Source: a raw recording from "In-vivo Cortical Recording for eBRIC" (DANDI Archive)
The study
The authors ask whether eBRIC, a red bioluminescent calcium indicator, can report sensory activity in the living mouse brain. Mice received AAV-hSyn-eBRIC in the whisker barrel cortex and a chronic cranial window, and were imaged under light isoflurane.

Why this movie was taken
It is one of several recordings testing, by wide-field laser speckle imaging, whether the injected region responds to electrical whisker-pad stimulation. Female mouse 582364L; label-free imaging of blood, not calcium. Top left: reflected light, vessels dark. Top right: reflectance change (darker = more haemoglobin absorption; black to white is -12.6% to +12.6%). Bottom left: speckle flow index, log scale (brighter = faster). Bottom right: flow change (brighter = more flow; -43.6% to +43.6%). Changes are against each pixel's median over the clip, not a pre-stimulus baseline; mid-grey is no change. 146 frames, 1 s each, 0-145 s; each averages four raw frames per signal. Flow also has a 3-frame running mean, and its change is spatially smoothed, so brief or fine events are blurred. Motion is uncorrected. Stimulus times, injection site, wavelengths and spatial scale are not given.

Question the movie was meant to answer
Do blood flow and reflectance change over the imaged cortex during the recording, and if so where and when?

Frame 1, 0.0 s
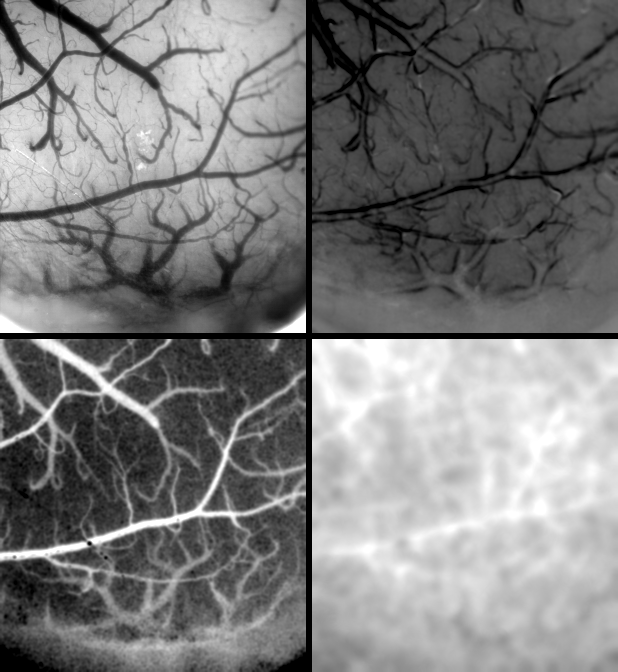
The system is the living mouse cortex and the blood supply on its surface. Pial arteries send penetrating branches down to the capillaries, and veins return the blood to the surface. When neurons fire, they and neighbouring astrocytes normally signal arteriolar muscle to relax, so local flow and blood volume rise within seconds. The recording tests whether whisker-pad stimulation evokes this response; it reports blood, not neuronal calcium.

The long, smooth vessel crossing mid-field, with fast flow, is probably an artery. The broad, dark tree converging toward the lower window edge, with a weaker flow signal, is probably venous, as is the thick dark trunk at the upper left.

The cortex begins dilated. Tissue flow is about 29% above its clip median and reflectance about 6% below, so more haemoglobin absorbs light. The presumed artery is about 15% wider than its median, which darkens both its margins, and the upper-left trunk is several per cent wider. The lower veins have darkened too, though less than the tissue around them.

Dilation of arteries and veins together suggests a global cause. Isoflurane is a plausible one: in other mice it widened pial arteries and, even more, veins compared with ketamine-xylazine (PMC7317444). Blood pressure or arousal could contribute, and without stimulus times an evoked part cannot be excluded.

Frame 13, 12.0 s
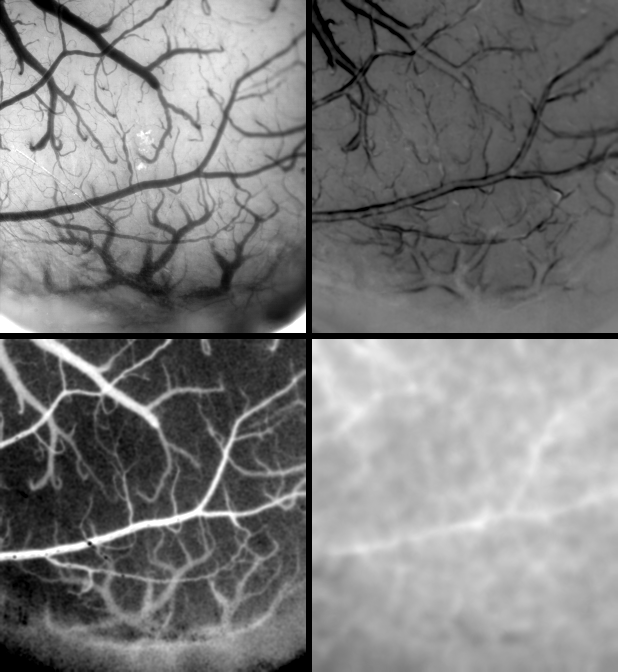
The cortex passes through one broad surge of blood flow and then begins to lose it. Flow climbs to its peak, about 33% above the clip median, near 6 s, stays high to about 9 s, then falls, with most of the drop between 9 and 11 s. The excess is greatest around the upper-left vessels and along the presumed artery and its ascending branch, but parenchyma across the window rises and falls too. Tissue reflectance is lowest near the peak and recovers only about a third of the way by 12 s, so blood volume has probably begun to fall but remains high.

Arteriolar muscle is probably regaining tone and raising resistance, though a fall in blood pressure would also lower flow. The presumed artery narrows only slightly, from about 15% to 12% above its median width, and it does not swell at the flow peak. Much of the rise and fall is therefore probably set by smaller arterioles downstream or by pressure.

The seconds-long time course would suit an evoked response, but the field-wide extent still favours a systemic or arousal-related cause, and no barrel-sized focus stands out.

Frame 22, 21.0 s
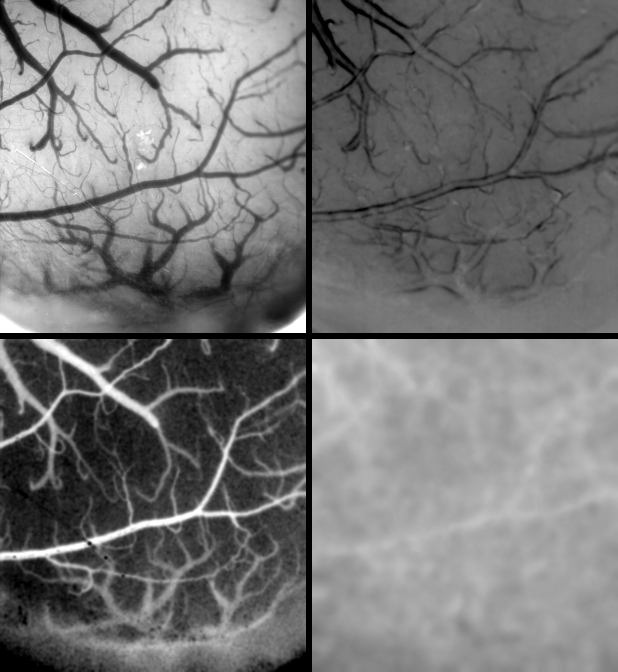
The cortex has a second, smaller surge of blood flow, and this one is regional. From 12 to 14 s flow rises by about 7-8 percentage points in tissue around and below the upper-left vessels but by only 1-2 points at the opposite side of the window. Tissue reflectance falls most in the same region, so blood volume probably rises there too. Both signals are reversing by 15-16 s. Flow then falls more gradually across the whole window and is about 13% above the clip median by 21 s.

A regional rise in flow with matching filling suggests that arterioles feeding that side briefly relaxed. This is the first change here that could be a local response to neuronal activity. However, it covers roughly a third of the window and runs off its edge, so it may belong to a larger territory, and without stimulus times an evoked response cannot be told from spontaneous activity or vasomotion. Slow arteriolar vasomotion near 0.1 Hz is known from other work (PMC11023696), and surges at 6 and 14 s would suit it, but two peaks cannot establish a rhythm.

The presumed artery simply keeps narrowing, to about 9% above its median width by 21 s, and takes no visible part in the surge.

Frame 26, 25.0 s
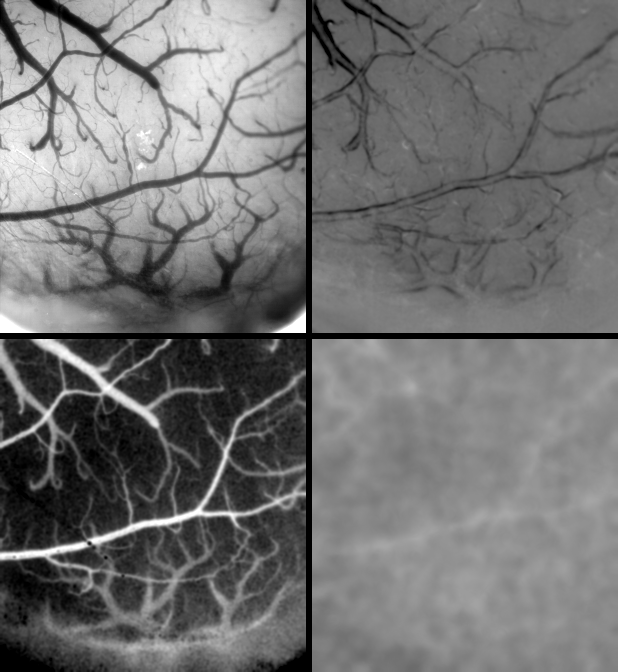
The cortex holds its modest excess of blood flow for about three seconds, then loses most of it in a field-wide step. Flow changes little from 21 to 24 s, with at most a faint rise near 22-23 s, then drops by 25 s to just above the clip median. Tissue reflectance begins to recover by 24 s, so blood volume is probably falling too. The apparent lead over flow is unreliable because flow is averaged over three frames.

Arterioles are probably regaining tone again, although a fall in blood pressure would look similar. The presumed artery still has dark margins and more excess flow than nearby parenchyma, so it probably remains somewhat dilated while downstream tissue nears its median.

A weak third cycle, about 8 s after the last, would fit vasomotion, but the hint at 22-23 s is too small to establish it. The decline spans the window, with tissue above the artery slightly lower than below it, and leaves no barrel-sized focus.

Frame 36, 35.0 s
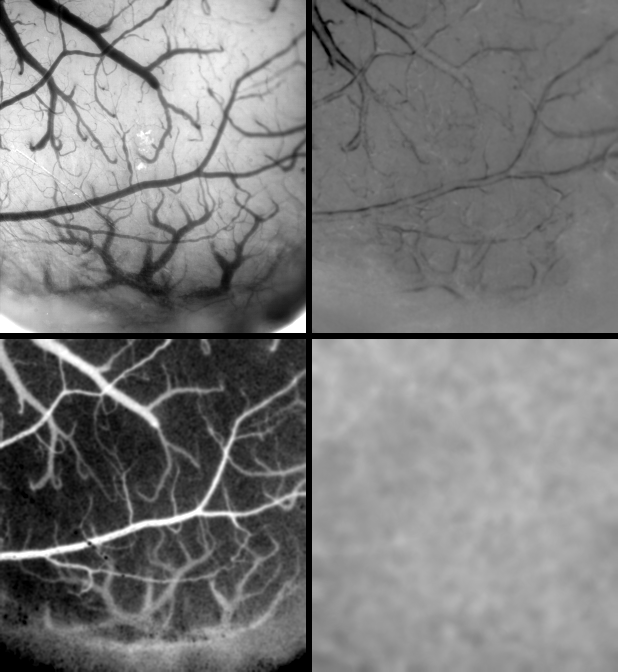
The cortex reaches a brief low in flow near 26 s, close to its clip median, then recovers unevenly into a new field-wide rise. Tissue reflectance comes almost back to its median at 27 s, so blood volume probably empties with the flow. Flow partly returns to about 9% above median at 29 s, dips again near 31 s and climbs to about 12-13% by 34-35 s, while reflectance falls again to a minimum at 34 s, so blood volume probably refills too.

This rise differs from the earlier state. The presumed artery continues to narrow steadily, from about 7% to 4% above its median width, and its flow excess fades until it barely stands out from the parenchyma. Its extra dilation is subsiding even as tissue perfusion increases. Smaller arterioles are probably relaxing downstream, or blood pressure is rising; the matched change in blood volume makes tissue motion an unlikely explanation.

Surges now follow one another at about 6 s, after earlier gaps of 8-9 s, so any vasomotion is irregular. The rise is broad, with no barrel-sized focus, so arousal or systemic change remains likelier than a local evoked response.

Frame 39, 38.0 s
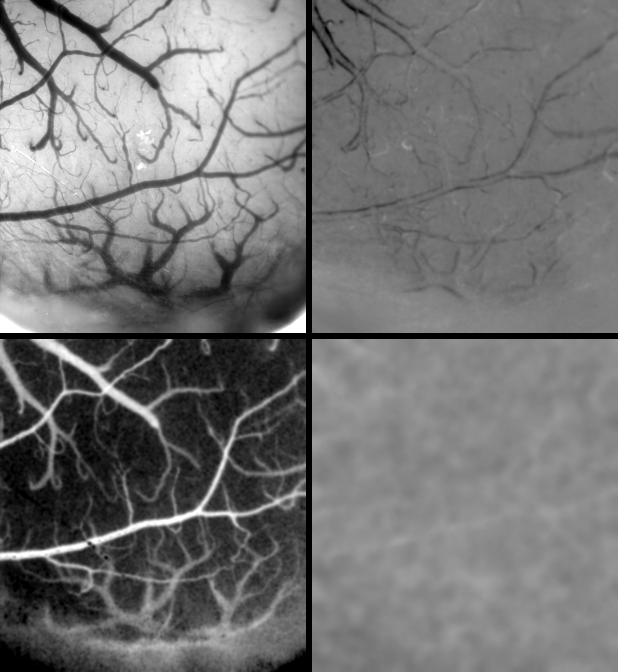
The cortex loses its brief excess of blood flow almost as quickly as it gained it. Flow falls across the window from 35 s, steadily through 36 and 37 s, and by 38 s parenchyma is only about 4% above its clip median.

Tissue reflectance has already risen by 36 s, from its low at 34 s, and then slips back slightly by 38 s. Blood volume therefore probably falls with flow at first and then levels off, which supports real emptying of vessels rather than tissue motion alone.

As parenchymal flow drops, the presumed artery stands out again as a faint line of excess flow, while its width hardly changes, staying about 4% above its median. Most of the artery's early dilation has gone, but a little remains, and the steady width suggests that it is not driving this pulse. Downstream arterioles may have relaxed and then regained tone, or blood pressure may have pulsed. The change is field-wide, with no barrel-sized focus to suggest a local whisker response.

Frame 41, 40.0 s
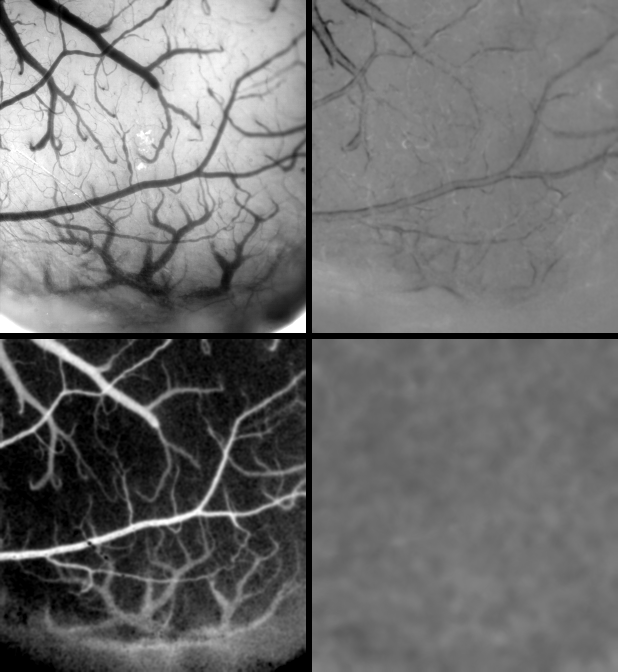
The cortex keeps losing blood flow and, for the first time in these notes, falls clearly below its clip median. Parenchymal flow reaches about the median at 39 s and is about 6% below it across the window by 40 s. The presumed artery's flow excess fades almost completely, yet it is still about 4% wider than its median, so it remains slightly dilated while carrying little extra flow.

Tissue reflectance holds level to 39 s and then rises by about 1% at 40 s, so blood volume is probably falling too. The veins lighten together with the tissue, as expected if they also hold a little less absorbing haemoglobin; a separate change in their oxygenation cannot be read from this.

A persistently wide artery with falling flow would suit constriction of downstream arterioles or lower blood pressure. This is not necessarily a post-stimulus undershoot, because the reference is the clip median, and no barrel-sized focus appears.

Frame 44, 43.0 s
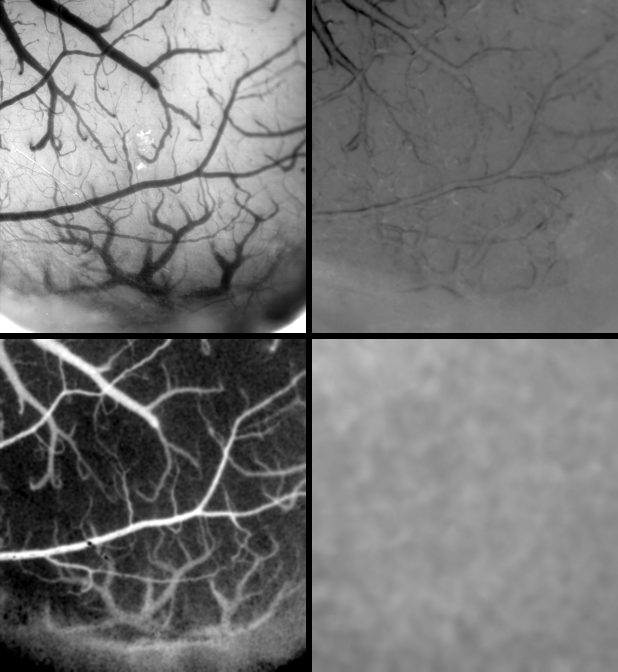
The cortex reverses its fall in blood flow and enters a new surge that spans the window but is strongest on one side. Flow edges up at 41 s, passes its clip median at 42 s and is about 8% above it by 43 s. The gain from 40 s is about 19 percentage points around the upper-left vessels but only 9-11 points toward the lower veins and the far side. Tissue reflectance rises slightly to 41 s, then drops by about 3% by 43 s, most in the same upper-left region, so blood volume is probably rising with flow. This pairing makes real vascular filling likelier than tissue motion alone.

Arterioles are probably relaxing, more on that side than elsewhere, or blood pressure is rising and that territory responds more. The upper-left vein darkens along with its surrounding tissue. The presumed artery keeps its width, about 3% above median, and adds little flow excess, so the surge probably arises in smaller vessels.

This rise comes about 8 s after the one at 35 s and shares its upper-left emphasis with the surge at 14 s. That modestly supports slow vasomotion or repeated regional activation, though regular stimuli or arousal could do the same. The emphasis is broad and reaches the window edge, so it is not a clear barrel-sized focus.

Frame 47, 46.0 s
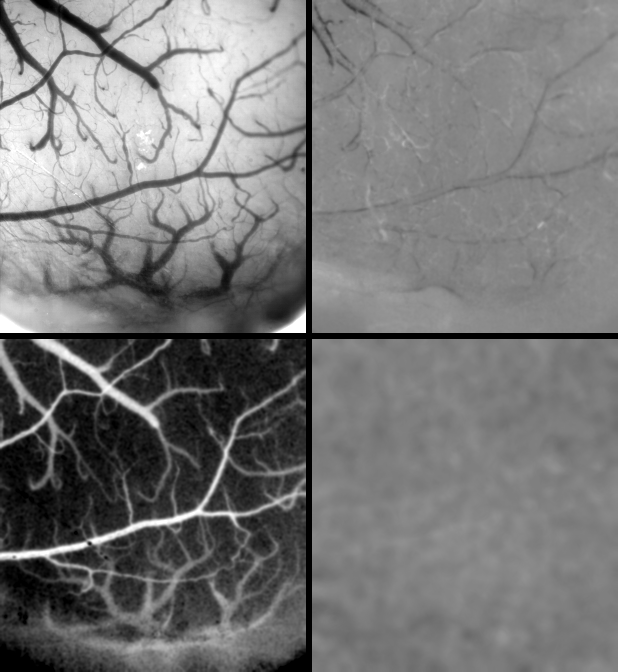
The cortex ends its latest surge of blood flow and gives back the blood volume it had gained. Flow stays high through 44 s, drops across the window at 45 s and reaches about its clip median by 46 s, falling furthest around the upper-left vessels, where it had risen most. Tissue reflectance rises in parallel, most sharply from 44 to 45 s, and finishes slightly above its median, so less haemoglobin now absorbs light. This matched rise and fall supports real filling and emptying of vessels over tissue motion alone.

Arteriolar muscle is probably regaining tone, or blood pressure is falling. Several fine vessels above and across the left part of the presumed artery turn pale by 46 s, suggesting that they have narrowed or hold less blood, although a very slight shift could add to this. The artery itself narrows only a little, to about 2% above its median width, with a faint flow excess. The large upper-left vein lightens together with the tissue around it, so it too probably holds a little less blood.

The fall spans the window, without a barrel-sized focus.

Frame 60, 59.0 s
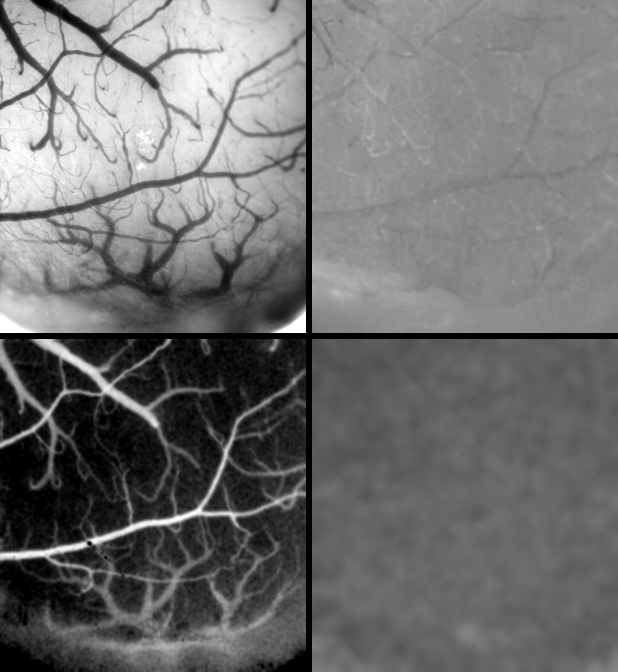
The cortex makes a modest recovery in blood flow, then sinks to its lowest perfusion in these notes. Flow is 2-4% above its clip median from 48 to 52 s, with the presumed artery faintly leading the parenchyma. It falls below median by 55 s, changes little to 57 s and drops again by 59 s to about 10% below, most in tissue around the upper-left vessels.

Tissue reflectance dips at 52 and 57 s and is higher at 55 and 59 s, so blood volume probably fluctuates on the way down. At 59 s, pale fine vessels above the left part of the artery would fit arteriolar narrowing, although slight motion could add to this. The artery has by now lost nearly all its extra width, retaining less than 1%, and has almost no flow excess. Loss of dilation and lower flow therefore agree over this minute, although lower blood pressure remains possible.

The decline spans the window, with no barrel-sized focus.

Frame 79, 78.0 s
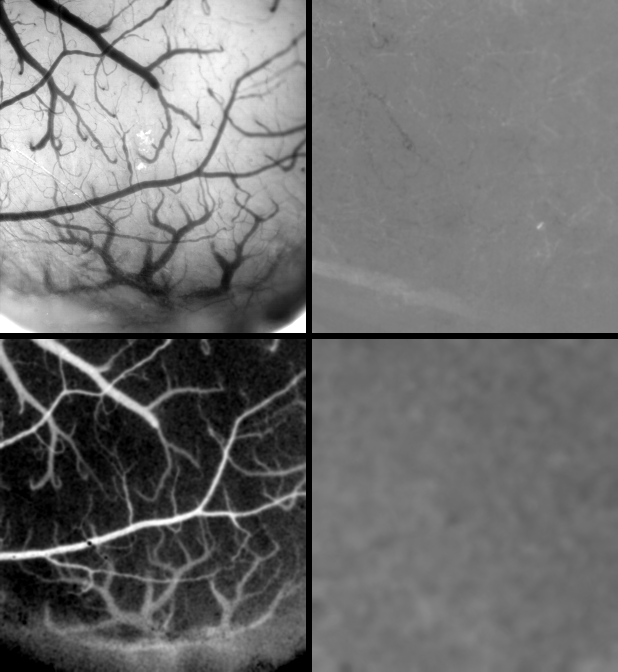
The cortex settles into a low-flow state and only partly recovers. Flow eases from about 10% below its clip median at 59 s to 7% below at 61-62 s, dips again at 63-64 s, then drifts between about 4% and 8% below, with small rises near 67 and 74 s, and is still 5-6% below at 78 s. From 65 s the deficit is smaller on the side of the upper-left vessels than toward the upper right, so part of the recovery is regional. Tissue reflectance rises briefly at 63-64 s and is about its median at 65 s, so blood volume probably recovers more fully than flow.

The presumed artery reaches its median width by about 60-65 s, so its slow narrowing from the dilated start is nearly complete. At 65 s it even shows a slightly larger flow deficit than nearby parenchyma. Downstream arterioles may have relaxed as the artery regained tone, though a small pressure change could contribute.

From 68 s, a fine vessel above the left part of the artery darkens, most clearly near its tip. It may be holding more blood, but slight displacement remains possible. The regional emphasis is broad and runs off the window, and no barrel-sized focus appears.

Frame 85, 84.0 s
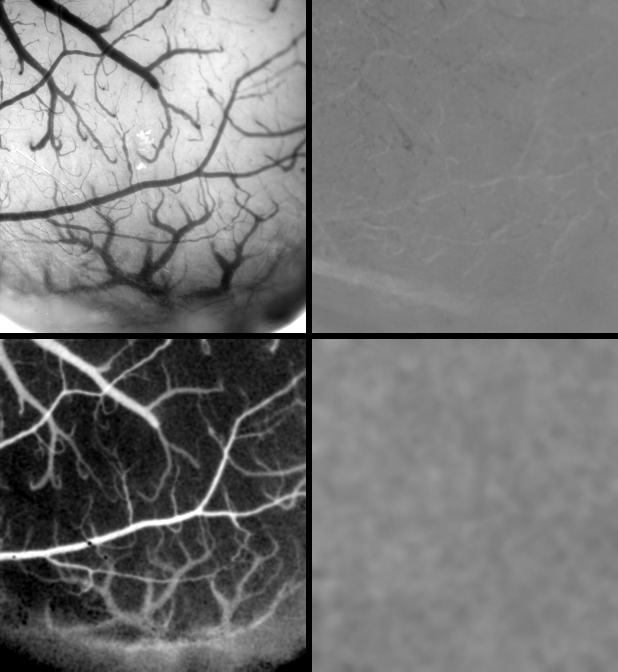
The cortex leaves its mild low-flow state and regains blood flow across the window. Flow stays below its clip median through 81 s, begins to rise at 82 s and is slightly above median by 84 s, with the left side leading and the right lagging. Tissue reflectance changes little, perhaps dipping slightly at the end, so any gain in blood volume is small.

The presumed artery does not seem to widen with this rise. By 84 s it and its ascending branch carry thin pale lines, as does a narrow, fast-flowing vessel at the upper left that is probably also arterial. They may be slightly narrower than usual, although small motion could contribute. More flow without wider surface arteries would fit relaxation of downstream arterioles or higher blood pressure.

The fine vessel that had darkened above the artery fades around 80-82 s and darkens again by 84 s, making sustained filling less likely. No barrel-sized focus appears.

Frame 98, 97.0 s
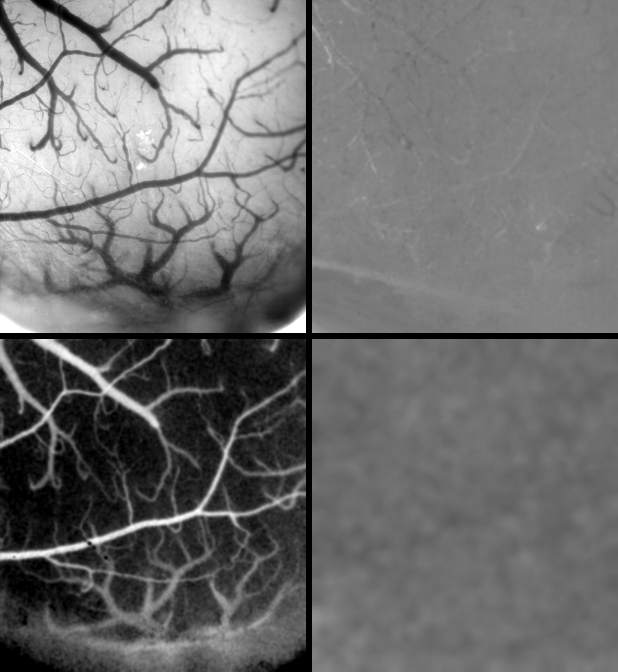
The cortex keeps blood flow near its clip median for about ten seconds, then drops clearly below it. The excess at 84 s is gone by 87 s, while tissue reflectance rises by about 1.6%, so some blood volume is probably lost too. Flow then recovers to a small excess at 93-95 s as reflectance falls back. This rise is regional: at 95 s flow is 4-5% above median around the upper-left vessels but slightly below median on the far side, and tissue and vein branches on the same side darken, suggesting that they fill. By 97 s flow has fallen by about 6% below median across the window. Reflectance has only just begun to rise, but flow is averaged over neighbouring seconds, so this small offset is not evidence that flow and volume have separated.

The presumed artery now lags behind the tissue: at 95-97 s its middle stretch shows a faint extra flow deficit, and it is about 1% narrower than its median, the reverse of its early dilation. Its narrowing is too slow and small to explain the sudden drop, which more probably reflects downstream arterioles or blood pressure. No barrel-sized focus appears.

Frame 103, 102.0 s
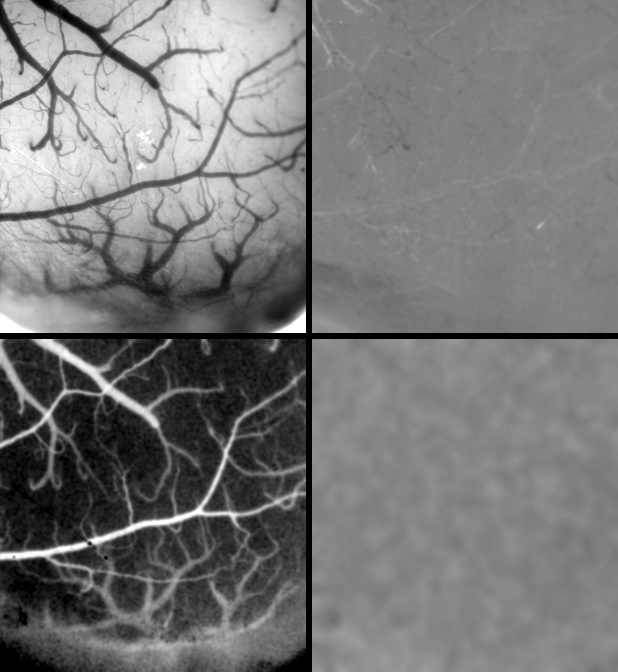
The cortex reaches a brief flow low and then swings back to a small excess. Flow falls to about 9-10% below its clip median at 98-99 s, starts to recover at 100 s and is about 2% above median by 102 s, with the side of the upper-left vessels leading. Tissue reflectance rises to about 1.3% above its median at 98-99 s and eases back by 102 s, so blood volume probably dips and refills with the flow.

The presumed artery again does not widen as flow returns; it stays about 1-1.5% narrower than its median. Its faint extra flow deficit fades, but by 102 s it and its branches carry clearer pale lines, as if still slightly constricted. Relaxation of smaller downstream arterioles, or a pressure rise, could restore flow without it.

Shading near the lower window edge switches abruptly between 99 and 100 s, but the vessels do not move with it, so it probably lies outside the cortex and does not explain the recovery. The recovery is field-wide, with no barrel-sized focus.

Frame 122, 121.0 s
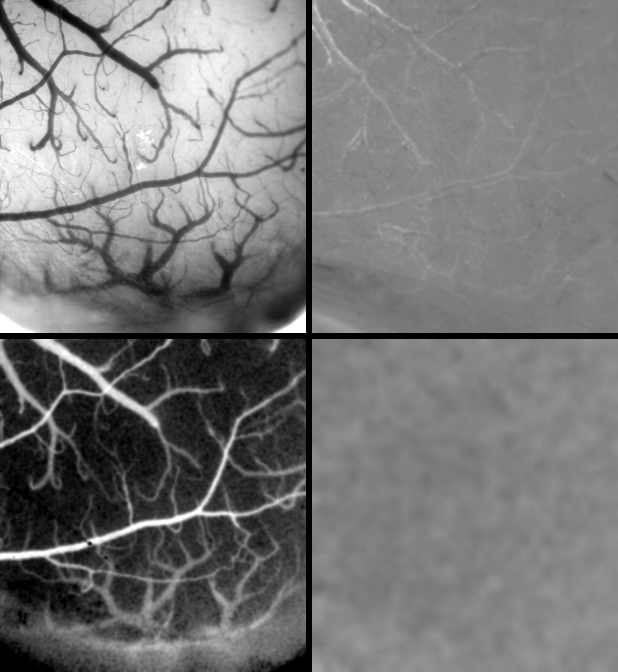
The cortex keeps its blood flow close to the clip median, with swings of a few per cent. Flow peaks near 103 s, and by 105 s the remaining excess lies on the right while the left has returned to median. It sinks to about 2% below median at 109-110 s, rises to about 5% above at 113-114 s, again more on the right, falls to about 4% below at 118-119 s and is back near median by 121 s.

Tissue reflectance is slightly low at 109-112 s, before the flow peak, and slightly high at 120-121 s, after the flow trough. Blood volume and flow are thus only loosely coupled in these small swings, unlike the larger early surges, and no fixed lag can be claimed.

The presumed artery carries pale lines, in places along both margins, and is about 2% narrower than its median, which fits slight narrowing better than displacement. The upper-left vein and its branches also pale by 121 s; the vein is about 1-2% narrower, so reduced filling is the likeliest reason.

Shifting left and right emphasis suggests that neighbouring arterial territories relax and constrict partly out of step, although blood pressure may contribute. No barrel-sized focus appears.

